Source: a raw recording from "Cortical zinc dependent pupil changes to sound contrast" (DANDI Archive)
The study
Awake head-fixed mice hear background sounds (dynamic random chords) of equal mean level but low or high contrast (narrow or wide spread of sound levels) while auditory cortex is imaged and the pupil filmed. The authors ask whether contrast affects pupil diameter and whether synaptic zinc is involved, using the extracellular zinc chelator ZX1, ACSF vehicle and ZnT3 knockout mice.

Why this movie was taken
It is one of many trials, a baseline in a ZnT3 wild-type male (42 days) before any chelator; not chosen for what it shows. Two-photon imaging of right auditory cortex, 5 frames/s; viral GCaMP6f (CaMKII promoter, mainly excitatory neurons) brightens as calcium rises with firing. Left: fluorescence, fixed contrast. Right: dF/F against each pixel's 25th percentile in the clip, -6.7% (black) to +81.3% (white); field-wide mottling there can be the brain shifting in depth. No sound 0-4 s; low contrast (50-60 dB) 4-14 s; high contrast (40-70 dB) 14-24 s; no sound from 24 s to the end at 33.8 s. Authors' motion-corrected copy, smoothed over three frames; bleaching uncorrected; scale not recorded; eye not shown; may be rotated or mirrored.

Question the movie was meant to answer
Does fluorescence of cells in this field change with sound onset, contrast switch or sound offset, or not, and where?

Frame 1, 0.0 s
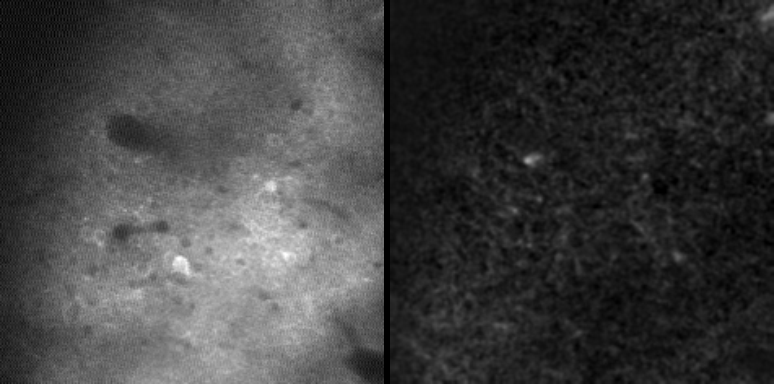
This is the excitatory network of a mouse's right auditory cortex, filmed in silence four seconds before sound begins. GCaMP6f, expressed mainly in pyramidal neurons, reports calcium entering as they fire. The even haze is neuropil, the mesh of labelled dendrites and axons. A few cell bodies stand out within it, some as faint rings, probably because the indicator is largely kept out of the nucleus. The large dark gaps are most likely blood vessels in or above the plane, and the smaller ones could be unlabelled cells or capillaries.

Auditory cortical neurons normally fire sparsely at rest, often respond to sound onset or offset, and in other work adjust their gain to contrast. Zinc released with glutamate from ZnT3-loaded vesicles can tune that gain; here it is intact, so this trial is a baseline for sound onset, the contrast switch and offset.

The network looks quiet now: dF/F is low almost everywhere, except for a compact spot beside the largest vessel and a few weaker points. These probably reflect spontaneous calcium in single cells or processes, since no sound is playing. The brightest cell body in the fluorescence shows little dF/F, so its brightness probably reflects high indicator content or steadily raised calcium, not a current transient.

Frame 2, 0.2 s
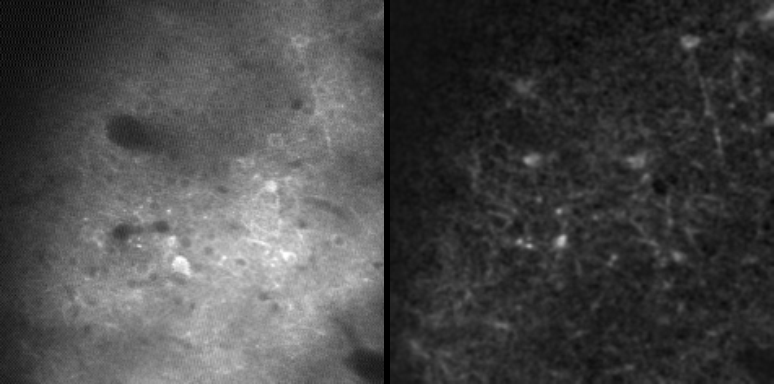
A scattered group of excitatory neurons and their processes brightens together in silence, probably a brief burst of spontaneous, partly synchronous firing. With no sound playing, this cannot be a response to the stimulus. Several cell bodies newly rise in dF/F, the strongest beside the brightest cell of the fluorescence view, while the cell next to the largest vessel stays active. A thin, beaded neurite lights up in line with one newly bright soma; it is probably that cell's dendrite, filling with calcium as spikes spread back from the soma. Bright points beside the smaller vessels may be boutons or neurites cut in cross-section.

GCaMP6f can rise within one frame, so the speed fits firing. Fine rings and fibres also sharpen across the neuropil, however, so a small depth shift could contribute, although the vessel gaps hold their positions. How these cells decay should help separate the two. Either way, pre-sound activity already fluctuates, so a sound response must exceed it.

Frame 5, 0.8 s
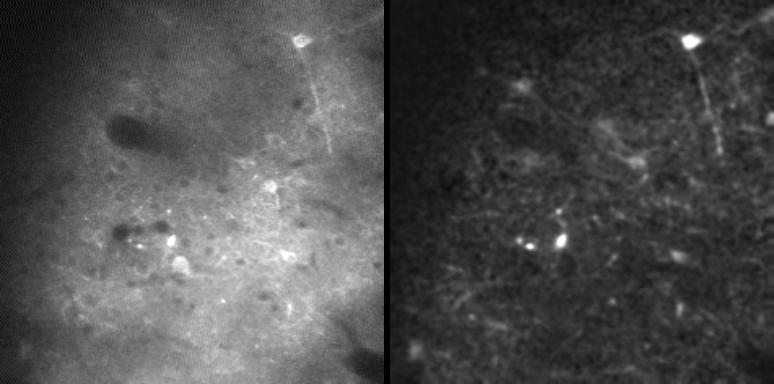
Particular excitatory neurons keep gaining calcium in silence, on top of a broad swell across the neuropil. The haze between cells now stands about 9 to 16% above its quiet level, against about 2 to 3% over most of the field at the start, so many weakly active dendrites and axons probably share input. A depth shift can also brighten haze, and fine fibres still change, so some motion may contribute.

Single cells rise far more than this background. The soma with the long neurite climbs steeply over about 0.4 s to the top of the dF/F scale and stays there. Its neurite brightens along the same course, and thinner processes appear at other sides of the soma. This supports the earlier reading of a dendrite filling with calcium, probably from a burst of spikes, since GCaMP6f sums closely spaced spikes. At 5 frames/s, with smoothing, the direction of spread cannot be resolved.

The compact body near the brightest cell and the puncta beside the smaller vessels also rise together, so they may belong to one neuron or share input. Meanwhile the cell beside the largest vessel fades, as if its transient is decaying.

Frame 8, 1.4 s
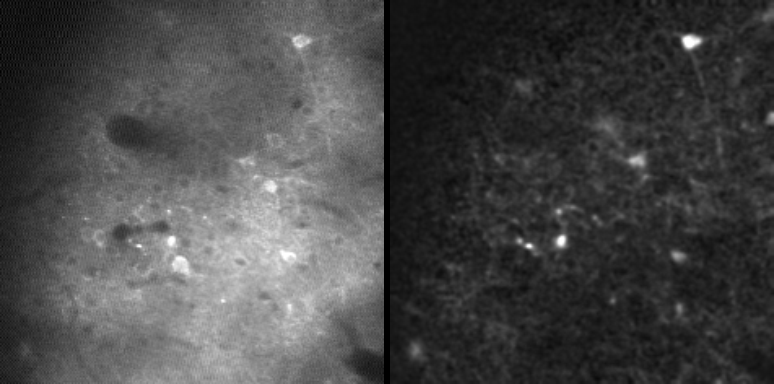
Calcium now appears to be falling in thin processes faster than in cell bodies. The long, beaded dendrite fades almost to background over about 0.6 s, while its soma stays at the top of the dF/F scale. The soma dims in the fluorescence view, so the saturated dF/F probably hides its own decay. The neuron near mid-field behaves similarly: its soma holds while its fine branches weaken. Thin dendrites have more membrane per volume, so pumps and exchangers can clear their calcium sooner after spiking slows.

A depth shift could produce the same pattern, since a thin process leaves the focal plane more easily than a soma. Ring-shaped cells become clearer beside the smaller vessels, the gaps between those vessels change slightly, and fibres dim across the neuropil. This weakens the earlier reading that the dendrite's brightening was calcium alone. The compact body and puncta near the smaller vessels stay bright, still in silence.

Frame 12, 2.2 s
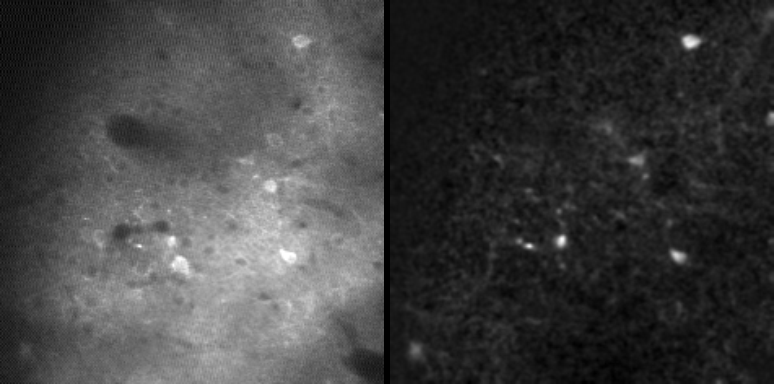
One excitatory neuron now gains calcium while most of its neighbours lose it, so spontaneous firing probably passes between cells rather than rising and falling together. The soma below and to one side of mid-field was already raised, and brightens further in both views, mainly from 1.6 to 2.0 s, then levels off, as expected if GCaMP6f sums a short spike burst that then slows. A depth shift could also bring a soma into better focus, but this one keeps its shape as it brightens.

Elsewhere the earlier burst winds down. The mid-field neuron fades, its neighbouring fibres dim, and the long dendrite is lost while its soma stays bright. Among the puncta beside the smaller vessels, the brightest keeps pace with the compact body and the others weaken, so a shared origin or shared input is still possible.

Neuropil dims broadly, and a small streak below the rising cell gives way to a faint ring. Some of this fading may therefore be a depth shift. Silence continues, leaving the pre-sound baseline uneven from cell to cell.

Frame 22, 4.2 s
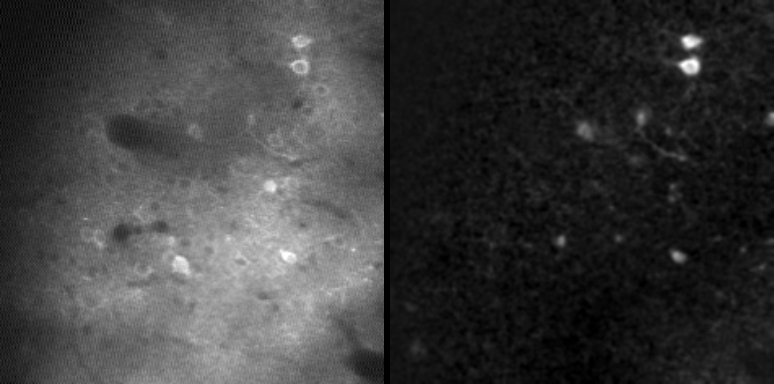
Two excitatory neurons switch on at about sound onset, making them the first candidates for an onset response. A ring-shaped soma next to the long-dendrite cell, barely above baseline at 3.8 s, is clearly up at 4.0 s and nears the top of the dF/F scale by 4.2 s with a short process visible. Another soma, toward mid-field, brightens with a curved neurite over the same frames. The steep rise probably reflects a spike burst, and its timing fits a start within the first 0.2 s of sound, but one trial with a restless baseline cannot show that sound caused it. The neuropil does not brighten broadly, so any response here is sparse.

Other cells followed their own course. A soma at the tip of the largest vessel rose between 3.2 and 3.8 s, before sound, and is already fading. The compact body and its neighbouring puncta dimmed, rebounded together, then dimmed again, which supports a shared origin or input. The long-dendrite soma also rebounded, roughly doubling its signal between 3.0 and 4.0 s, and its neurite reappeared at the peak before vanishing. A second spontaneous burst therefore explains the neurite better than a depth shift alone.

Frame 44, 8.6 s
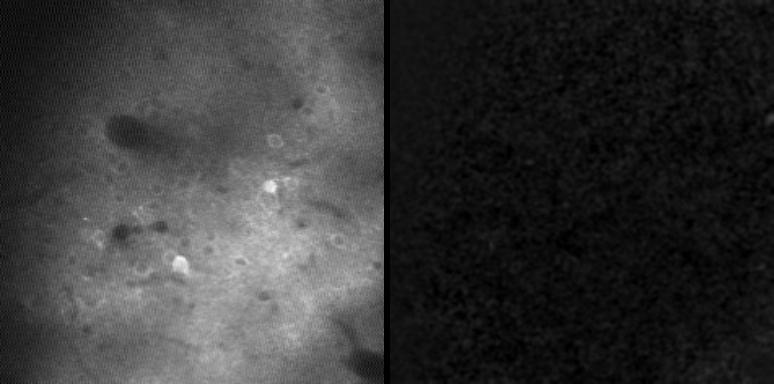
The excitatory network falls nearly silent while low-contrast sound continues, so this field shows no visible sustained drive. The cells that had held raised calcium through the silence give it up in the first seconds of sound: the lower mid-field neuron, steady until about 4.2 s, halves by 5.0 s and is near baseline by 7 s, and an edge soma falls by more than half but stays faintly active.

The ring-shaped onset candidate stays near the top of the dF/F scale at 5.0 s, drops steeply by 5.6 s and is almost gone by 7.2 s. Its neighbour lingers until about 7.8 s, with a small rebound near 6.4 s, perhaps from a few later spikes. The other candidate loses its curved neurite by 5.0 s, before its soma. This brief activity fits an adapting onset response or a spontaneous burst that happened to end under sound.

Around 6.4 s, several roughly parallel fibres brighten near the field's edge and vanish by 7.2 s; they could be active neurites, or neurites briefly entering focus.

Adaptation or recruited inhibition could explain the quiet. So could falling arousal, since the recorded pupil radius shrinks from 95 to 76% of its pre-sound mean. One trial cannot separate them. The ring-shaped cells and vessel gaps remain recognisable, so a large depth shift is unlikely.

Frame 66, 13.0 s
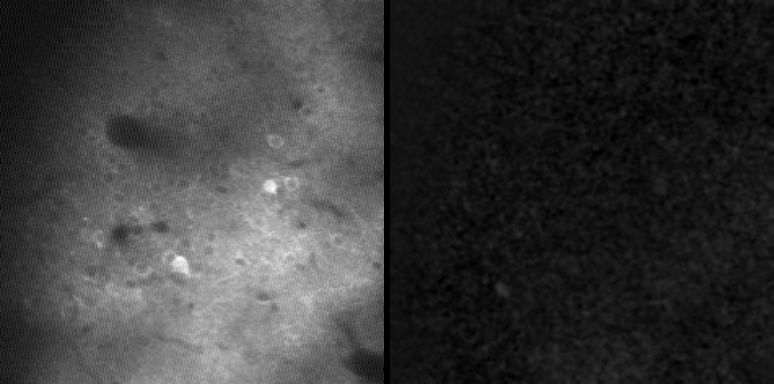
The excitatory network stays nearly quiet through almost all of the remaining low-contrast sound, with no large rise in calcium. The edge soma that was still faintly active has faded by 9.4 s. After that only weak signals appear: a small spot low in the field from about 10.6 to 11.6 s, and a faint curved neurite at 11.4 to 11.6 s that is gone by 12.2 s. A dim soma below the smaller vessels emerges at 12.2 s and reaches about 8% dF/F by 13.0 s. The lower-field neuropil is up only a percent or two. None approaches the earlier bursts. The neurite could be a dendrite briefly active or drifting into focus; a ring-shaped cell beside a bright soma also looks sharper at 13.0 s with little dF/F, which favours a slight depth shift there.

Quiet here means few detectable bursts, not no firing: GCaMP6f at this frame rate can miss single spikes. Adapted or inhibited neurons could still fire sparsely. The recorded pupil stays constricted, so low arousal could also keep the network calm. This gives the contrast switch, one second away, a steadier baseline than sound onset had.

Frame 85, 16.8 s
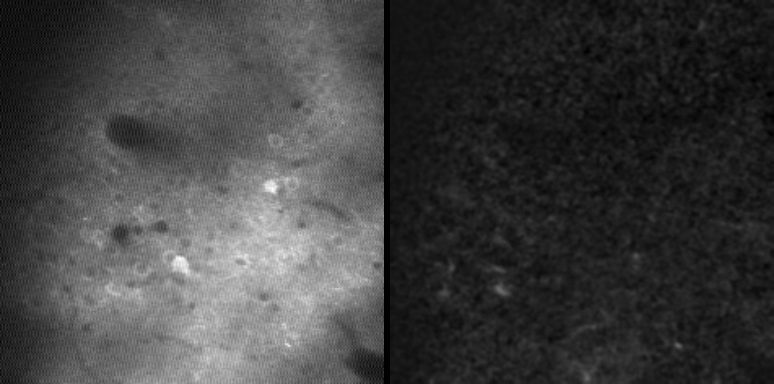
The switch to high contrast draws no broad or abrupt calcium rise from the excitatory network, but one neuron changes in step with it. The dim soma below the smaller vessels, already slightly active and weakening at 13.6 s, nearly doubles its signal above the surrounding neuropil between 13.8 and 14.2 s, from about 7 to 13% dF/F, and then holds or edges upward through 16.8 s. This makes it the best candidate for a contrast response, perhaps a few added spikes sustained by the louder peaks, though its activity before the switch, the small size and a single trial argue for caution.

The lower-field neuropil also rises by about 4%, but its climb begins around 13 s, before the switch, and partly subsides by 15 s, so the sound change cannot have started it.

Other elements join a little over one second after the switch. By 15.2 to 15.4 s a punctum low in the field, a faint curved neurite and a bright point at the lower edge appear, and small streaks show around the soma by 16.8 s. These could be dendrites or boutons becoming active, through slow gain adjustment or unrelated spontaneous firing. However, the isolated ring-shaped cell and the one beside the brightest soma fade, so a slight depth shift may contribute.

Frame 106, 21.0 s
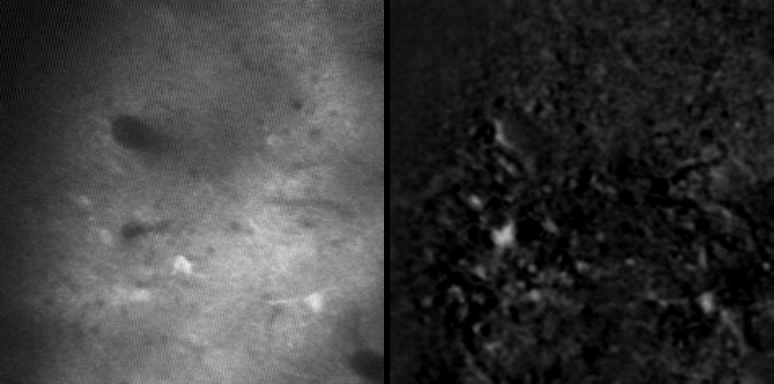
The cortex itself moves here, probably because the mouse shifts its body or strains against the head-fixation, so the late burst of dF/F is mostly not firing. Until 19.6 s the network stays calm under high contrast: the soma below the smaller vessels holds its modest signal, a low punctum persists, and the lower neuropil brightens faintly from 18.8 s, perhaps from weak, diffuse input.

Displacement begins by 20.4 s and is large by 21.0 s. The ring-shaped cells and the brightest mid-field soma leave the plane, the round gaps of the smaller vessels become one streak, and another soma with a thin process comes into view. The strongest dF/F lies where brighter tissue replaces a dark vessel, and a similar rim lines the largest vessel.

The new soma may be active, but its baseline came from different tissue. The recorded pupil radius rises from 65 to 77% of its pre-sound mean across these seconds, so the movement comes with rising arousal, as body twitches do in other work (PMC13326863), and arousal can alter cortical gain. Six seconds after the switch, this is no clear contrast response.

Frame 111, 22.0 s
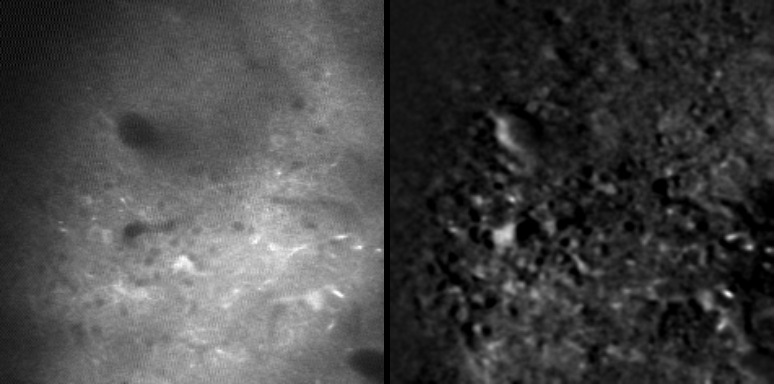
The cortex moves further and then swings partly back, so the brief flares here mostly record cells crossing the focal plane. Between 21.0 and 21.4 s, the soma with the thin process near the lower field brightens and broadens, while the bright soma below the smaller vessels fades almost completely. By 22.0 s both reverse, along with a short-lived dF/F spot beside the vessel streak. Opposite changes that undo themselves within a second, in step with the vessel streak shrinking and re-forming, fit displacement better than firing. The soma I thought might be active at 21.0 s therefore looks less convincing.

From 21.6 s, sharp puncta and short streaks appear near the field's edge, and by 22.0 s small dark, rounded gaps sharpen across the neuropil. These are probably neurites and unlabelled cells or capillaries in a plane that is now moving more slowly. Some neurites could also be active. The vessels have not regained their separate gaps, so recovery is incomplete with offset two seconds away.

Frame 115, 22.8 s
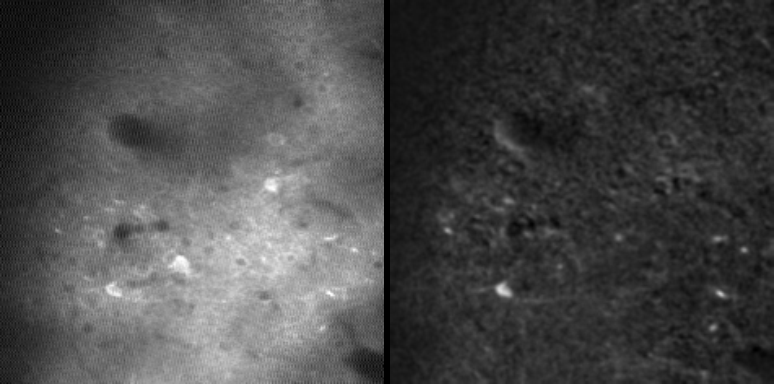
The cortex swings back close to its original plane, mostly between 22.4 and 22.8 s, and most of the late dF/F disappears with the displacement. The mid-field soma and its ring-shaped neighbour return as the smaller vessels begin to separate again. The bright patch over the vessel gap vanishes, confirming that it was mostly misplaced tissue rather than firing.

One neuron now stands out. The soma below the smaller vessels, the same cell that was modestly active from the contrast switch onward, re-emerges by 22.6 s and is bright at 22.8 s, at about twice its level before the movement, with a fine process on either side, one reaching far toward mid-field. Because the surrounding tissue is nearly back in register, this is probably real calcium from a spike burst filling soma and dendrites. The burst may have begun while the cell was out of focus, so its start is hidden.

Four puncta near the field's edge also persist at fixed places and may be active neurites, though a residual rim on the largest vessel shows that realignment is incomplete. High contrast is still playing, so this is not an offset response. The pupil is now clearly wider than before the movement, so arousal could be involved.

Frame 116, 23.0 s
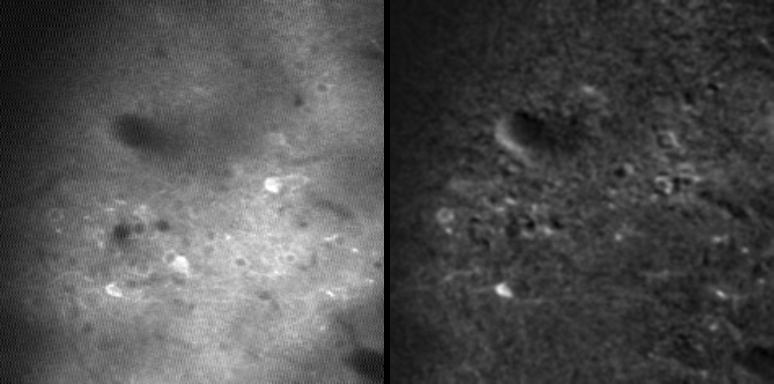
The cortex is still settling, and its plane now differs slightly from the one that set the baseline. In 0.2 s, ring-shaped cells sharpen together around mid-field, beside the lower mid-field soma and to one side of the smaller vessels, which separate into distinct gaps. Several of these rings and gaps carry paired bright and dark edges in dF/F, and the rim along the largest vessel strengthens. Cells scattered this widely are unlikely to gain calcium only at their outlines, so small shifts sideways or in depth explain this better than firing.

The neuron below the smaller vessels keeps a bright soma while its neighbours shift, so a spike burst remains plausible. Its long process toward mid-field has nearly gone, perhaps cleared of calcium but more likely tilted out of focus. The puncta near the field's edge also weaken. Sound is still playing, so the coming offset will have an unsteady baseline.

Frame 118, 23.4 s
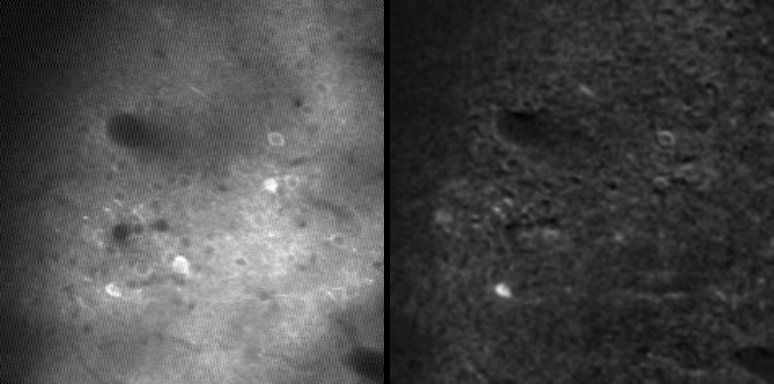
The cortex settles nearer its baseline position, and the neuron below the smaller vessels keeps its high calcium, which strengthens the case that it really fired. The rim along the largest vessel and the paired edges around mid-field fade steadily over 0.4 s, yet this soma stays the strongest dF/F signal in the field. A cell merely displaced into the plane should have faded with those edges. It probably fired a burst during or just after the movement, and GCaMP6f is slow to decay.

Focus is still drifting. The isolated ring-shaped cell sharpens, while the ring beside the lower mid-field soma disappears and the one near the opposite edge blurs, so these are probably small depth changes. The edge puncta mostly fade, making sustained firing there less likely. Faint, long fibres appear across the lower field; they could be active neurites or ones newly in focus. Offset is 0.6 s away, with the baseline calmer but not fully restored.

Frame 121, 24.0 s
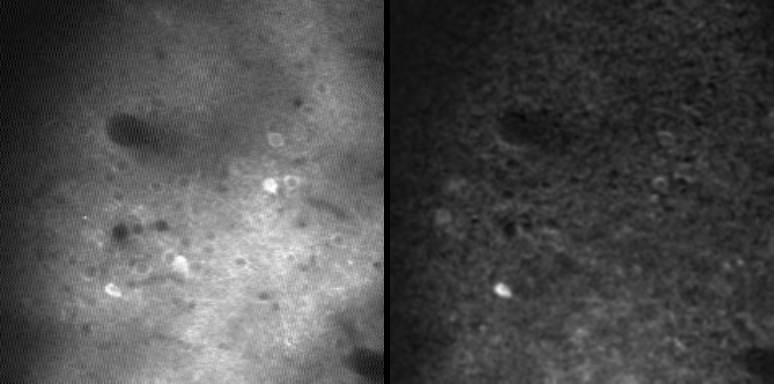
The neuropil across the lower field begins to gain calcium as the sound ends, but this cannot yet be called an offset response. A faint, diffuse rise is visible at 23.8 s and stronger at 24.0 s, without single cells standing out. It probably reflects many weakly active dendrites and axons, driven by shared input or by arousal after the movement. It seems to start just before offset, although smoothing over three frames could pull a very fast response one frame early.

Focus is still changing: the long fibres across the lower field fade by 23.6 to 23.8 s, while rings beside the lower mid-field soma and the mid-field soma sharpen by 24.0 s. The fibres were therefore probably passing through the plane, and some of the neuropil rise may share that cause.

The neuron below the smaller vessels stays bright, carrying its earlier calcium into the silence. Two dim soma-sized patches on the outer side of those vessels are too faint to interpret.

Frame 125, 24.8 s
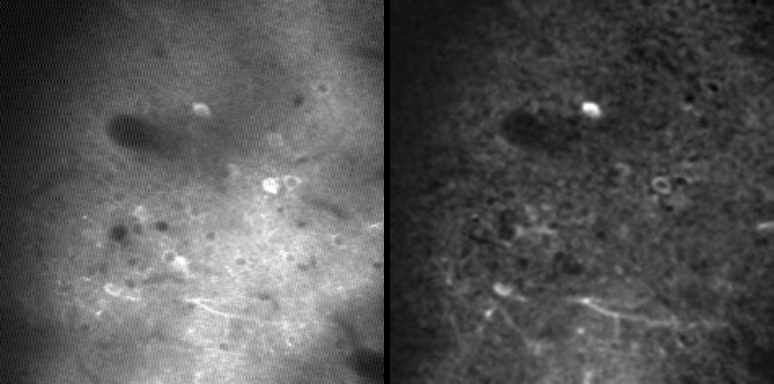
One excitatory neuron beside the largest vessel switches on just after sound ends, making it the clearest candidate for an offset response. Its soma is barely above its surroundings at 24.2 s, clear at 24.4 s and near the top of the dF/F scale by 24.8 s, a climb that fits GCaMP6f summing a spike burst. It showed no burst of its own in the opening silence or during sound; the cells active beside this vessel earlier lie elsewhere along it. That strengthens the candidate, though a first spontaneous burst remains possible.

The lower-field neuropil keeps climbing, to about 24% above its quiet level, and a long, branching neurite there, probably a dendrite, brightens over the same frames, as do a streak at the field's edge and thin fibres near the neuron below the smaller vessels. They may share activity after offset, but the plane is also drifting: the isolated ring-shaped cell fades and the lower mid-field soma shrinks by 24.8 s. Neurites entering focus could therefore contribute.

The neuron below the smaller vessels dims while its process reappears, so decay and refocusing are mixed there. Most other somata show no offset rise.

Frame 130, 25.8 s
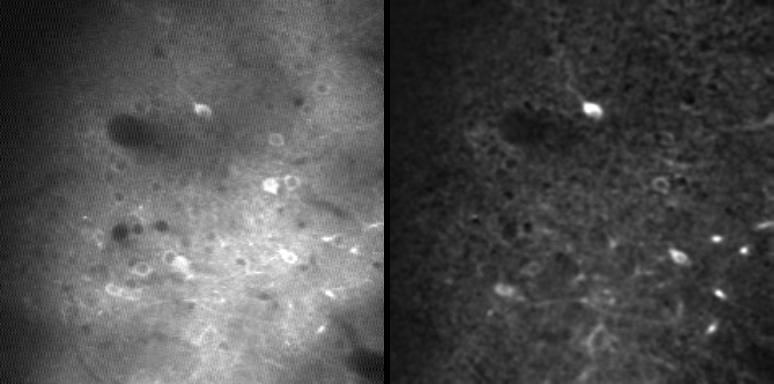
A second cluster of excitatory elements switches on in the silence, about 1.6 s after sound ends. A soma between mid-field and the field's edge is barely visible at 25.4 s, a faint outline at 25.6 s and bright throughout by 25.8 s. It is the lower neuron that was active through the opening silence and fell quiet under sound, so this looks like spontaneous activity returning rather than a cell tuned to offset.

Four compact puncta toward that edge flare over the same frames, at the sites that lit up at 22.8 s. They rise together, so they probably belong to one cell or one shared input. Because they flared then without this soma, and stayed dark during its opening activity, they are probably neurites of another neuron, or dendrites that this soma does not always follow.

The plane is also drifting: other ring-shaped cells sharpen and the smaller vessels separate further. Those rings gain little dF/F, so focus alone probably does not explain the bright soma.

The offset candidate beside the largest vessel dips at 25.4 s and then climbs again as the cluster flares, and a thin process extends from it by 25.8 s. Further spikes, perhaps from input shared with the cluster, explain this better than refocusing. Meanwhile the lower-field branching neurite fades from 25.2 s and the diffuse neuropil signal subsides, so any shared rise around offset lasted only a second or two.

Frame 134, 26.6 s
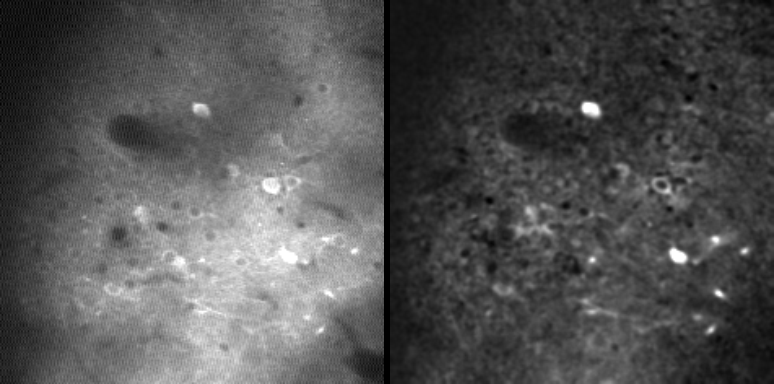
The neuron between mid-field and the field's edge keeps firing, or sums the burst it began: its soma reaches the top of the dF/F scale by 26.2 s and holds there, filled and bright in the fluorescence too. From 26.2 s a thin process runs from a small spot beside this soma to the nearest punctum. It could be the cell's dendrite, but the four puncta have risen and levelled off almost identically, while the soma follows its own course, so they share one source that need not be this cell. A neurite of another neuron passing beside the soma would look the same.

The cortex also shifts in depth from about 26.2 s, so the link may partly be newly in focus. The ring beside the brightest soma sharpens, the isolated ring blurs, and a branched patch of dF/F appears where the middle gap of the smaller vessels closes, so that patch is probably displaced tissue. Horizontal neurites in the lower field sharpen as older ones there fade, and could be either.

The offset candidate loses its process by 26.2 s while its soma stays saturated, probably mixing decay with defocus. It reached its highest level only as the cluster fired, so spontaneous or network bursting now explains this later activity better than offset.

